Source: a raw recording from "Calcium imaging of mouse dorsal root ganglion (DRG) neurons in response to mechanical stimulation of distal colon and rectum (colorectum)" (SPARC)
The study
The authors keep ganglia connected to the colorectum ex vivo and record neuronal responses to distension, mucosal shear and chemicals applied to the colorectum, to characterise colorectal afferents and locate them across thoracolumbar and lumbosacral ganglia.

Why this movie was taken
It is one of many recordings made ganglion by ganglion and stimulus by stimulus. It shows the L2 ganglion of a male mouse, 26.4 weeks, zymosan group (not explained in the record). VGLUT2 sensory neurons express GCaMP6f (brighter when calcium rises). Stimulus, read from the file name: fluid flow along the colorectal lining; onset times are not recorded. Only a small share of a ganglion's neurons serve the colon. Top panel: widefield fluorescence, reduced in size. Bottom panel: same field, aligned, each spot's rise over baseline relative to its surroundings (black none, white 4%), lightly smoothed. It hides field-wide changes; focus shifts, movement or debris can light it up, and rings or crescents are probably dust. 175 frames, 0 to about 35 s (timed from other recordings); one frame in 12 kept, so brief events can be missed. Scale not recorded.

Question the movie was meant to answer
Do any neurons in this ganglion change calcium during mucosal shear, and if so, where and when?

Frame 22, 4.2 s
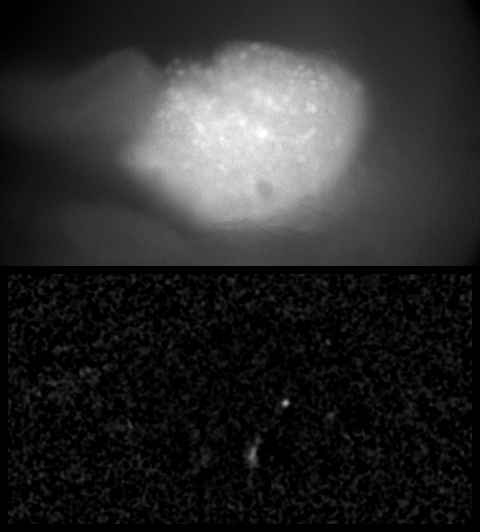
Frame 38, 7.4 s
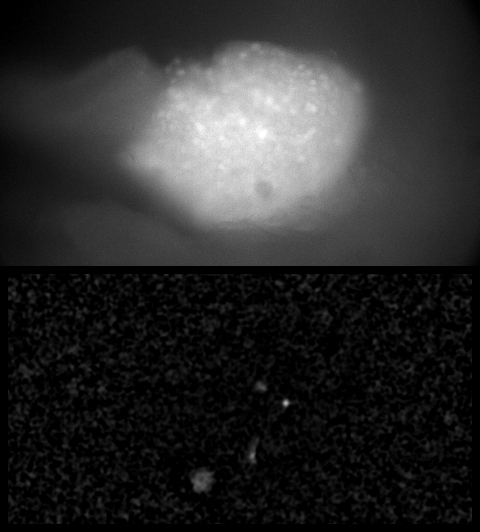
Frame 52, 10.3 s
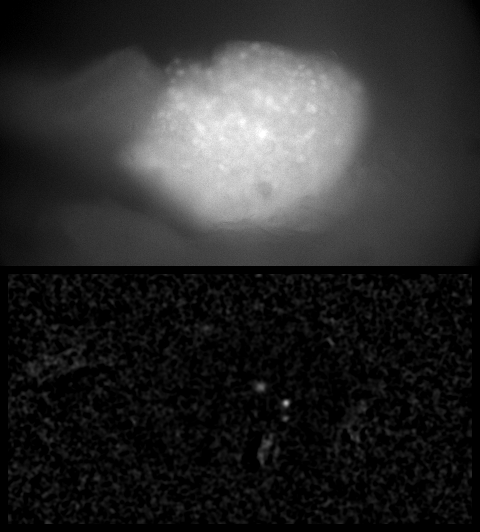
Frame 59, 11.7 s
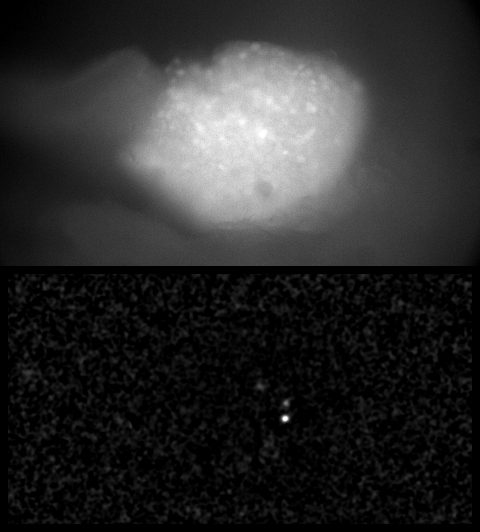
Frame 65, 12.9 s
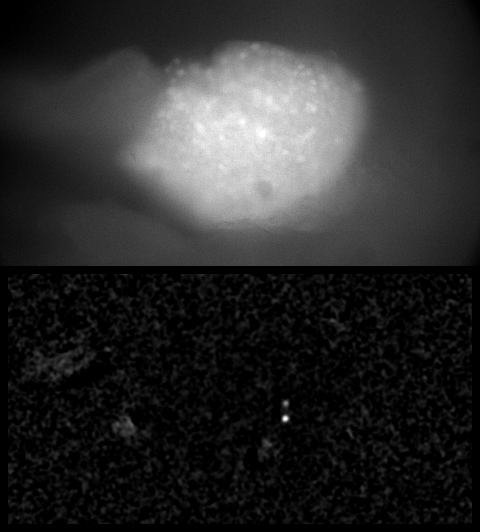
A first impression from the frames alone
One very large, mottled, fairly crisp-edged body flares once: possibly a cell cluster or neuron plus glia, not one blurred soma. Seen: the patch is at least three times as wide as the other active spots and roughly a tenth of the ganglion's length. In the close-ups at 7.4-8.9 s it looks mottled with a lobed, fairly definite outline, which does not sit easily with the notes' reading of a deep, blurred cell. Known: colonic afferent somata are mostly small to medium. Inference: it could be an unusually large (non-colonic or ectopically firing) neuron, several adjacent somata firing together, or a neuron with its satellite glia. The surround subtraction and smoothing could shape its rim.

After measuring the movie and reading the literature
A big flash, probably from a blurred source
In one of six recordings, a round patch about four times as wide as most active cells lit up once for about two seconds; it is slightly more likely to be one out-of-focus nerve cell than several neighbours firing together, but this movie cannot tell the two apart.

One event at one site, in one of six movies, is all there is. The tests that would decide its nature (a focal stack, the full-rate file, staining) cannot be run here, and two checks added on review went against my first answer. I therefore claim less.

What is seen: a round patch near the ganglion's lower margin brightened by 5% over its surroundings, against noise of 0.23%, for 1.8 s at half height. It is in the deposited pixels, so the processing did not create it. The tissue did not move and the patch stayed in place. It is about 22 px wide against 4-6 px for most active cells.

Two of the features offered for a cluster fail. The outline is nearly circular, and the edge is soft, falling over about 8 px; its crisp look probably comes from the rectified display (inference). The mottle is uncertain: shared texture lies between the 90th and 95th percentile of control sites, but the residual is twice that of a simulated single disc. Nor is the patch the smooth bell that the first reader said would refute the idea; it is flat-topped.

All parts rise and fall together. A lag of 0.4 s between halves would have shown; one of 0.2 s would not, because only one frame in twelve is kept.

I put 50% on one out-of-focus neuron. The width exceeds the 10-40 um given for these neurons if the field is 1.9 mm, no such outline is visible at rest, and the region is among the least sharp tenth of the tissue. Against this, another active spot in an equally unsharp place is compact. The profile fits a 27 px object with mild blur slightly better than a far-defocused soma, and neither well. With equal apertures the patch gives 2.3 times the light of the brightest of four other L2 events, though only 1.3 times an L5 event.

I put 30% on several neighbouring neurons firing together. Simulated blurred clusters come close to the data. Glia are unlikely, since the sensor is driven by VGLUT2-Cre and the rim does not lag.

The site is silent in three other recordings of this ganglion. No second patch was confirmed in five other movies; the strongest hit was a registration error of mine. With no stimulus times, the event cannot be tied to mucosal shear.

The source passages read do not mention it. The nearest opened work is clustered firing after nerve injury (PMC12140901); only a possible single event without nerve injury would be new.

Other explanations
1. Several adjacent neurons firing together, blurred, about 30%. For: the 27 px object with mild blur fits slightly better, light output is high for L2, residual texture is about twice the single-disc simulation. Against: one-component time course, parts within about 0.4 s, near-circular outline. Simulated tightly focused clusters (sigma 2.1 px) leave residual SD 0.85-3.97, against 0.41; but 3 cells at sigma 5 give r 0.37 and SD 0.33, close to the data (0.44, 0.41), closer than a single disc (r -0.01, SD 0.22). Not excluded.

2. One genuinely huge neuron near focus, about 3%. About 90-108 um on the inferred scale against 10-40 um; no resting outline.

3. Neuron plus satellite glia, about 3%. The sensor is Cre-dependent under VGLUT2-Cre, so glia should not carry it (inference; stray recombination untested). Rim and core half-rise together, 37.95 and 38.01. Glial signals are mostly not time-locked to neuronal firing (PMC11024818).

4. Motion, dust, debris or focus shift, about 4%. Shifts 0.04 px or less, fixed centroid, single monopolar rise and fall; stationary out-of-plane debris not formally excluded.

5. Other, such as a fibre bundle, non-neuronal cell or hidden vessel change, about 10%; untested.

Processing: projection, surround subtraction, smoothing or decimation did not create the event, which is in raw single frames. They could account for the crisp look (rectified, surround-subtracted display; inference). The size reduction may have removed fine cell borders, and keeping 1 frame in 12 hides any order faster than about 0.2 s.

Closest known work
Nearest for the cluster reading: PMC12140901 (opened, passages): adjacent DRG neurons firing together in neuropathic mice in vivo. Same idea; there nerve injury and many events, here one unresolved disc, ex vivo, zymosan group. Left as new if it were a cluster: one possible event without nerve injury, in one ganglion. Its antecedent PMC8776619 could not be opened.

Nearest for the single-neuron reading: PMC5962542 (opened, passages): out-of-focus light in widefield neuronal imaging causes haze and overlap of neighbouring signals; brain, not DRG. Nothing new is left under this reading.

PMC7991386 (opened, passages): same preparation and optics; event not described in the passages read.

PMC6513768 (opened, passages): related colorectum-DRG recordings, L5-S1; colorectal neurons mostly small or medium and sparsely spread without clustering; imaging 40-70 um below the surface.

PMC11024818 (opened, passages): satellite-glia calcium in vivo, mostly not time-locked to neurons; uses a glial Cre.

PMC9330736 (not opened; abstract): chemically driven neuron-glia signalling in DRG.

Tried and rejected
Motion, saturation and drifting debris: not the cause. Sequential recruitment: none found, detection limit between 0.2 and 0.4 s. Tightly focused clusters: would leave more texture. Same site in three other L2 movies: silent. Lyr1 and Lyr2 as a focal pair: failed, since the two shear recordings look alike (0.15 px offset) and only one has the event. Patch-sized search: the large L6 hit was my own registration error. Photometry with unequal apertures overstated the light excess as 3.4-fold; replaced by equal apertures. Sphere-plus-blur fit: degenerate, and the preferred model changed with the grid. Using low local sharpness as proof of defocus: weakened by a compact spot in an equally unsharp place. Several automatic event fits in a check and edge fits in a check failed and are not used.

